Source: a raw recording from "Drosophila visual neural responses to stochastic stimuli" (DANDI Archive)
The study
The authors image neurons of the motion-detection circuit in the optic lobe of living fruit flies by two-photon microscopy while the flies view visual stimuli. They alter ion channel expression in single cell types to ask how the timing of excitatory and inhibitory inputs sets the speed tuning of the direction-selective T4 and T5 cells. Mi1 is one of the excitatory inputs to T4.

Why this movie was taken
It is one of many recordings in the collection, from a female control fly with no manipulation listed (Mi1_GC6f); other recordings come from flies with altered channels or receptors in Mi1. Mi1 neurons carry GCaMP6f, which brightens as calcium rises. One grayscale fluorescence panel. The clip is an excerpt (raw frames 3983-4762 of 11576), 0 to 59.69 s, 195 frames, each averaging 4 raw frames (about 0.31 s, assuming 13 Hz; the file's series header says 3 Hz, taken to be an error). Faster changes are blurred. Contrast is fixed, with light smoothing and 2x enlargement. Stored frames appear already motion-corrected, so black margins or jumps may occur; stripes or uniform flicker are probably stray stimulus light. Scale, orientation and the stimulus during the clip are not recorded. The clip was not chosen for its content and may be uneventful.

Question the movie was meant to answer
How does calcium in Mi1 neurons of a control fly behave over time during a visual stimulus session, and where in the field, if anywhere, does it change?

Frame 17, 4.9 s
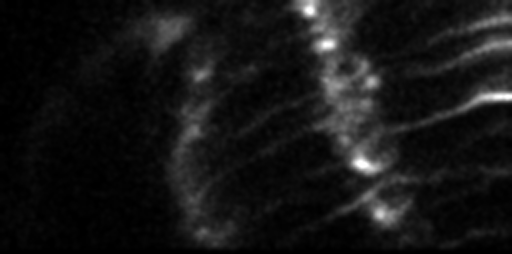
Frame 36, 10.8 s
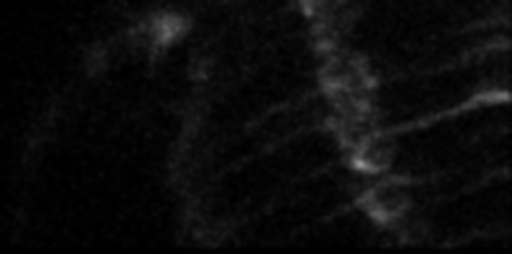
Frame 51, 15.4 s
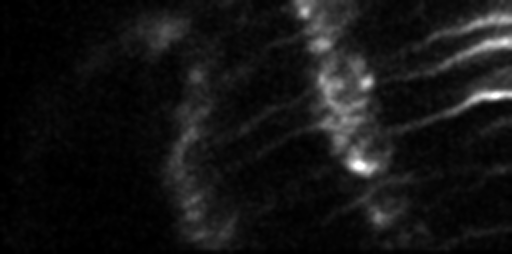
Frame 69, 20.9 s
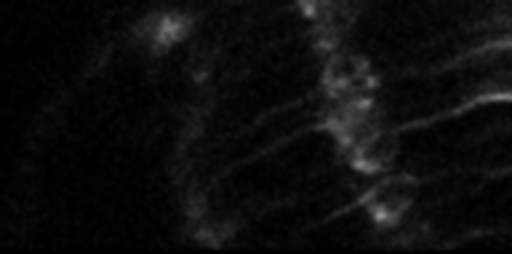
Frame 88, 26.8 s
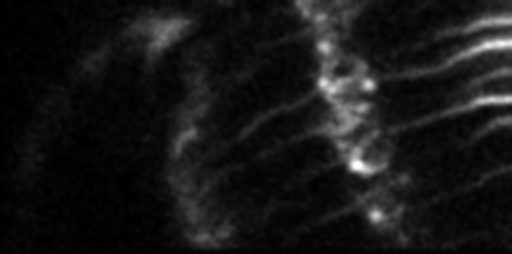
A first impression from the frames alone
Upper columns brighten early and the bright cup late in several of the slow cycles. Seen: the columns share the cycle of about 10 s, but they seem to run through it in a similar order. Upper far-side neurites and columns fade from about 6.8 to 10.2 s and from 15.4 to 20.0 s while the middle neurite and bright cup hold. At 34.8 to 35.7 s the upper neurites lead and the cup jumps only at 36.3 s, then stays prominent to 39.7 s. At 44.9 s the upper neurites are bright and the middle one faint, and this reverses by 47.7 to 49.2 s. Between 56.6 and 58.5 s the cup again holds while the upper columns weaken. The 25 to 30 s cycle shows the order poorly, and the sharp falls are shared. Established: Mi1 is columnar and retinotopic. Inference: a stimulus that moves, expands or changes gradually across visual space could give neighbouring Mi1 cells different phases within one cycle; slower local adaptation or feedback could do the same. Cycle-locked brain movement in depth is a serious alternative. The notes recorded these episodes one by one without linking them.

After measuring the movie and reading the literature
Some fly visual columns fade before their neighbours
In one fly, during a 10-second rhythm shared by the whole field, some columns of Mi1 visual neurons fade about one to three seconds before others in most cycles, although their fast flicker is simultaneous; the cause is untested.

What is missing comes first. The test that would settle the cause, alignment to the stimulus, cannot be run because the stimulus file and full recording are absent; depth was not measured; and the graded pattern was found in 0 of 5 other movies.

Mi1 neurons in this fly brighten together about every 10 s, and all five other movies, from control and altered flies, share that period. A period common to different flies suggests the stimulus; this is inference.

Within the cycle, four of eight structures checked (two upper neurites, one upper column spot and a neurite below the middle one) run 0.8-1.9 s ahead of the bright cup in all six cycles. The columns just beneath the upper spot do not, so the first reader's 'upper columns' is too broad and there is no top-to-bottom wave. The firmer part is the fading: the early group fades first in six of six cycles by half-height and five of five usable cycles by fixed threshold. The earlier rise is weak, one frame in three of five cycles at the fixed clip-mean threshold.

The differences follow columns. A traced axon slopes 0.52, and slow signals left after removing the shared trace match between distal and proximal bands along that slope (r 0.42 at 0.5, 0.54 at 0.6) but not at equal height (-0.23). In-plane motion leaves most lags unchanged, yet it correlates with the early-minus-late signal and partly affects the lower neurite's lag. Focus change is weakened, not excluded.

Fast fluctuations are simultaneous between early and late structures, as field-wide flicker would give. Earlier fading on a shared drive suits columns with different slow kinetics, but shift and kinetic models are not separated, and a spatially varying stimulus added to flicker remains possible. Adaptation and surround suppression are untested.

Related behaviour appears in one other fly, control 3136: edge spots are roughly opposite in phase to the rest, 6/6 cycles in the proximal band and 5/6 in the distal. Whether it is the same phenomenon is unknown.

Six cycles, structures picked after the fact and uncorrected p values of 0.002-0.045 leave room for chance. Averaging four frames cannot create lags of seconds.

The source paper could not be read. Printed work shows Mi1 transient and plateau responses to 5 s flashes (PMC13211874) and surround-dependent time courses in medulla neurons (PMC10256145). Column-by-column slow phase was not seen in the passages read. I judge this a modest new case of a known kind, in one fly.

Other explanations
(1) Stimulus that varies across space (sweep, expansion, or local patches on top of shared flicker): about 20%. For: graded phase that follows columns, and the shift-model results above. Against: fast flicker is field-wide and simultaneous; lower neurite breaks the order; three movies nearly synchronous. Not excluded without the stimulus file. (2) Cycle-locked motion or focus: about 12%. For: registration shifts correlate with early-minus-late signal (whole-field dy -0.49, upper columns -0.64); middle neurite centroid correlates 0.56 with it in its width and its width has 13% of its power at 10 s; neurites dim and brighten over tens of seconds. Against: whole-field dy has 6.6% of power at 10 s; removing in-plane shift and squares leaves lags -1.9, -1.5, -1.2 s (motion R2 0.02-0.15 for most ROIs, 0.27 for the lower neurite, whose lag then becomes +2.5 and +0.1 s in two cycles); residuals match along axons and not at equal height. Depth was not measured; a tilted plane could mimic some of this. (3) Mixture of in-phase and roughly antiphase columns: R2 0.79 for (325,45), 0.83 proximal band, only 0.21 and 0.27 for neurites 1 and 2; at most part of the answer. (4) Chance or slow unrelated activity over six cycles: about 13%; few cycles, post hoc ROIs, uncorrected p.

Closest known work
Nearest opened: PMC10256145 (passages). Same: Mi1 with GCaMP6f among the cells; contrast normalization by a dynamic surround alters amplitude and time course. Differs: 1 s steps centred on single cells. Left as new: slow (seconds) phase differences between columns under a shared drive, the same in two bands of a column; not seen in the passages read. PMC13211874 (opened, passages). Same: Mi1 gives a transient then plateau to 5 s full-field flashes (10 s epoch), and C2 feedback sharpens timing. Differs: responses averaged; no column-by-column slow phase seen in passages read. PMC8967382 (opening of abstract only): contrast and luminance channels; not the same. Matulis et al. 2020 on contrast adaptation is cited in PMC10256145; I did not find it open.

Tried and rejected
Simple top-to-bottom wave: contradicted by y 82 and the lower neurite. In-plane motion as sole cause: not supported except that the lower neurite's lag is partly sensitive to it. Pure cup+top mixture: fails for neurites. Early rise as the main feature: shrinks at a fixed threshold. Repeated stimulus seed: fast autocorrelation at cycle multiples -0.01 to 0.24 in the main clip and between-movie best matches 0.27-0.46 with no null; undecided. Blob detection missed most far-side neurites, and edge pixels were excluded. Averaging and excerpting: 4-frame averaging (0.31 s) cannot make 1-3 s lags, but hides fast order and limits the 0.3 s rise differences; the excerpt gives only six cycles, so a chance run or slow drift is possible; fixed contrast, gamma and background were tested and do not matter; saturation is negligible. It is a single optical plane, so depth change is not excluded. Prior motion correction could hide or add small shifts.

